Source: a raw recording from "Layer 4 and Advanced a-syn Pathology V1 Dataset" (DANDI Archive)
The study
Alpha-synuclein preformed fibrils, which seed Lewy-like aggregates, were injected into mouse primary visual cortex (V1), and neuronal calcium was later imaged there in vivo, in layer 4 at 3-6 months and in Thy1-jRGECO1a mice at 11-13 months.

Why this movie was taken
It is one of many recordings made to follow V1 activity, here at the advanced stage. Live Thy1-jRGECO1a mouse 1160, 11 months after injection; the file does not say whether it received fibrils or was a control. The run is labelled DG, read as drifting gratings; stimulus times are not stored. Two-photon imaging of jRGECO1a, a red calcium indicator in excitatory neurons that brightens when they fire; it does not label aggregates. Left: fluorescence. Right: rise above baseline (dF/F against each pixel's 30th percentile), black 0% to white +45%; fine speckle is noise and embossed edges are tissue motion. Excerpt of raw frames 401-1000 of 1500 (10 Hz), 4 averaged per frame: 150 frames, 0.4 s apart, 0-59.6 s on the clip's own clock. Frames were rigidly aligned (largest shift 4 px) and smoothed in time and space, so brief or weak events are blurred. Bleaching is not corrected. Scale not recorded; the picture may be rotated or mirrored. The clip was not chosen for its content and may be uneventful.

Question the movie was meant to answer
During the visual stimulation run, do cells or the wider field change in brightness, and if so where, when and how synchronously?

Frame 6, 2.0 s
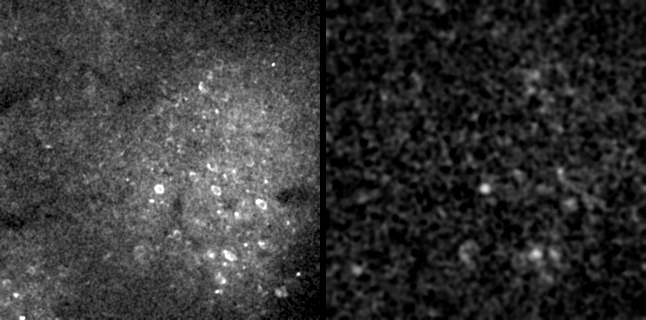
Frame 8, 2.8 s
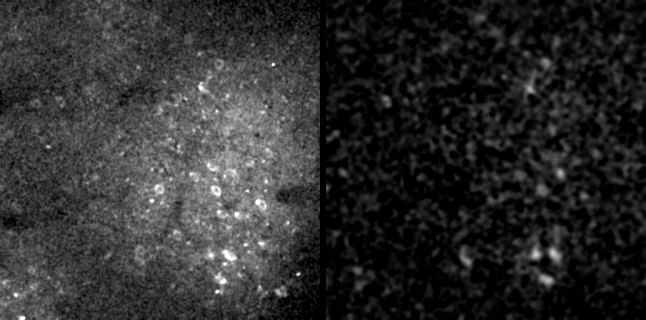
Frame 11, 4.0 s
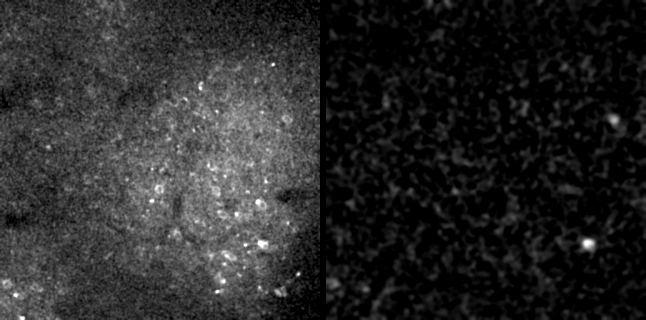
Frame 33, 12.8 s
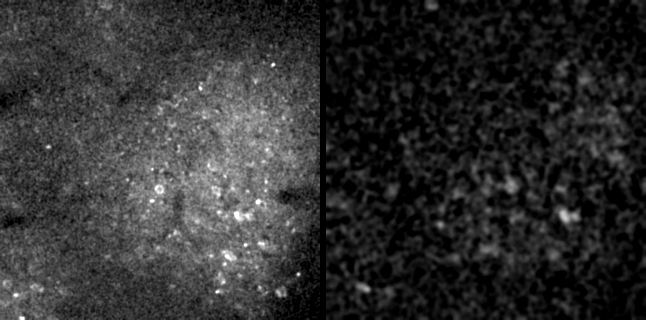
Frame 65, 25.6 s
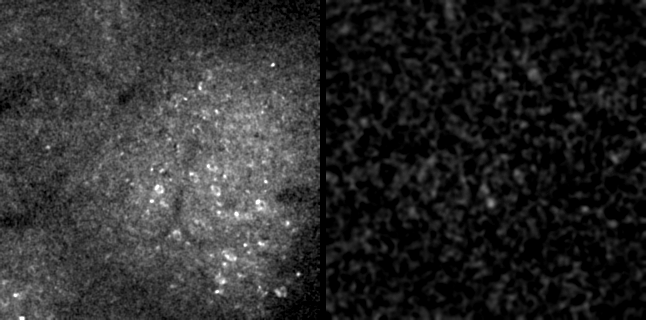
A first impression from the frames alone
Size of the 4 s rises waxes and wanes with a period of about 24 s (six cycles). Seen: the fifteen rises are not random in size. In the notes, the sizes from 2 s onward run roughly 4-5, 5, 4, 9, 14-15, 10, 5, 4, 4-5, 9, 10-11, 11, 7 and 6% (the last was not given a number). Each value resembles the one six cycles later: 9 and 9, 14-15 and 11, 10 and 11, 5 and 7, 4 and 6. The kymograph shows the same two bright clusters, about 13-22 s and 38-46 s, with weak stretches between. Inference: either a fixed repeating stimulus sequence (six conditions, for example) drives neuropil unequally, or a slow state oscillation (arousal, or vessel tone of roughly 0.04 Hz) scales the response. The notes report the variable sizes but not this slow structure. Only about two periods are visible, so chance remains possible.

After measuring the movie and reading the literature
Visual response strength swells twice per minute
In this one clip, 15 four-second brightenings of a mouse's visual cortex swell and fade twice, about 24 seconds apart, but largely different cells take part each time and the same mouse's second grating run lacks the pattern; the cause is untested, and a drifting brain state or chance grouping fits better than a fixed stimulus cycle.

The decisive tests could not be run: the stimulus order, pupil, running and the raw frames that would show the next strong group are not available. The pattern is seen; its cause is untested.

The cortex brightens as a whole every 4 s, and across the 15 rises in this clip the size waxes and wanes twice: 4.6, 5.3, 4.3, 9.3, 14.6, 10.4, 5.0, 3.6, 4.5, 9.2, 10.8, 10.8, 7.2, 5.8, 4.5%. Sizes correlate six rises apart at 0.88 (p 0.006 after searching lags) or 0.94 by cycle mean (p 0.003), but one trough-based measure is not significant (p 0.19). Whether lag six is sharp depends on the measure. Motion and light leak do not explain it, and simulated equal rises put through the same averaging vary by only about 4%. The excerpt itself limits us to two cycles.

If six conditions came in fixed order, the same cells should fire six rises apart. In this clip they do not: mean pattern correlation -0.06 (p 0.45), and in the three strong pairs only 1 cell is active in both members against 3.3 expected. A planted repeat was found in 77% of simulations. The best non-adjacent match is five rises apart, 22 and 42 s, with 4 shared cells. What follows the envelope is how many cells join, from 1-2% to 15% of 100 regions, even with field brightness divided out (r 0.86).

Several measurements go against a simple gain account. Recruitment follows rise size clearly in only 2 of 4 grating clips. Mouse 1166 has a faint lag-six cell repeat (p 0.004 uncorrected) and a near phase, so a fixed sequence in some runs stays possible. Against any general rhythm, the same mouse's second grating run, mouse 1161 and the same mouse's spontaneous run lack the envelope; the cell test has almost no power in the two grating clips.

By inference, a shared response gain drifting over tens of seconds is the leading reading (about 45%), with chance grouping (28%) and a fixed sequence (20%) close behind. Population-wide gain linked to running is known in mouse V1 (PMC11575896), and state-dependent coherent neuropil variation too (PMC5519560). Only the 24 s spacing, in one clip, is left as new. Nothing here bears on alpha-synuclein, since this mouse's injection is unknown. The dataset record does not mention the envelope, and no source paper was found.

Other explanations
1. Chance grouping of variable or shuffled-condition responses: about 28%. For: two cycles only, period picked after looking, clearly absent in 2 of 3 other usable grating clips, one size measure gives p 0.19. Against: corrected p 0.003-0.012 by the other measures.
2. Fixed six-condition stimulus sequence: about 20%. For: lag 6 0.88-0.94 here; in mouse 1166 the cell pattern repeats weakly at lag 6 (0.02, p 0.008; 0.035, p 0.004; uncorrected), the neuropil map too (p 0.03), and the 24 s phase from run start is near (1.70 vs 2.17 of 6; folded r 0.56 at zero shift, 0.82 at shift 1). Against: no cell or map repeat in this clip; the best non-adjacent cell match is lag 5 (22 and 42 s, r 0.35 vs shuffle limit 0.23; 4 shared cells of 15 and 12; visible), as a shuffled order could give; same mouse's second run and 1161 show no lag-6 size pattern. Not tested there by cells: planted-signal power was 0% and 5%. A condition that changes overall drive but not cell identity, or a sequence used in some runs only, is not excluded.
3. Genuine 0.04 Hz internal oscillation (arousal or vessel tone): about 5%. Against: absent in the same mouse's spontaneous and second grating runs. Vessel tone was not measured.
4. Motion, leak, bleaching, averaging or display: under 2%.

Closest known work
Nearest, PMC11575896 (opened, passages): grating responses in mouse and marmoset V1 share a trial-to-trial population gain, higher in mice when running, with running alternating on slow or fast time scales. Same: one common factor scaling many cells. Differs: spikes, running measured; no 24 s period in the passages read. Left as new: only the roughly 24 s spacing of two humps in one clip. PMC5519560 (opened, passages): neuropil responses to gratings in mouse V1, stimulus-independent changes coherent over at least 200 um and dependent on brain state; no slow envelope in the passages read. PMC8643497 (opened, passages): alpha-synuclein fibrils, somatosensory cortex, raised activity and whisking-linked synchrony; no gratings, no slow envelope in the passages read. PMC10781645 (abstract only): tens-of-seconds to minutes oscillations in entorhinal cortex. PMC11023696 (abstract only): a 0.25 Hz visual stimulus entrains vessel tone in mouse cortex; same cadence as the 4 s rises, but vessels. PMC6181368 (abstract only): Thy1-jRGECO1a lines.

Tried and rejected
Could not be run: strong group at 62-70 s, stimulus, pupil and running logs (not in the files). Rejected: screen light leak and motion, averaging or sampling beat. Response sizes aligned across clips in run time: no consistent match (main vs same-mouse run r 0.23, 9 rises). Six-step repeat of cells: not found here (power 77%), weakly present in 1166 (power 100%), untestable in the other 1160 run (0%) and 1161 (5%). Neuropil maps in 1166 and 1161 also exceed chance at lag 3 (p 0.003, 0.013, uncorrected), unexplained. My first active-cell measure could have been inflated by field gain; recomputed with that divided out it holds in this clip (0.86) but not in all others. ROIs are automatic bright spots, not hand-checked.

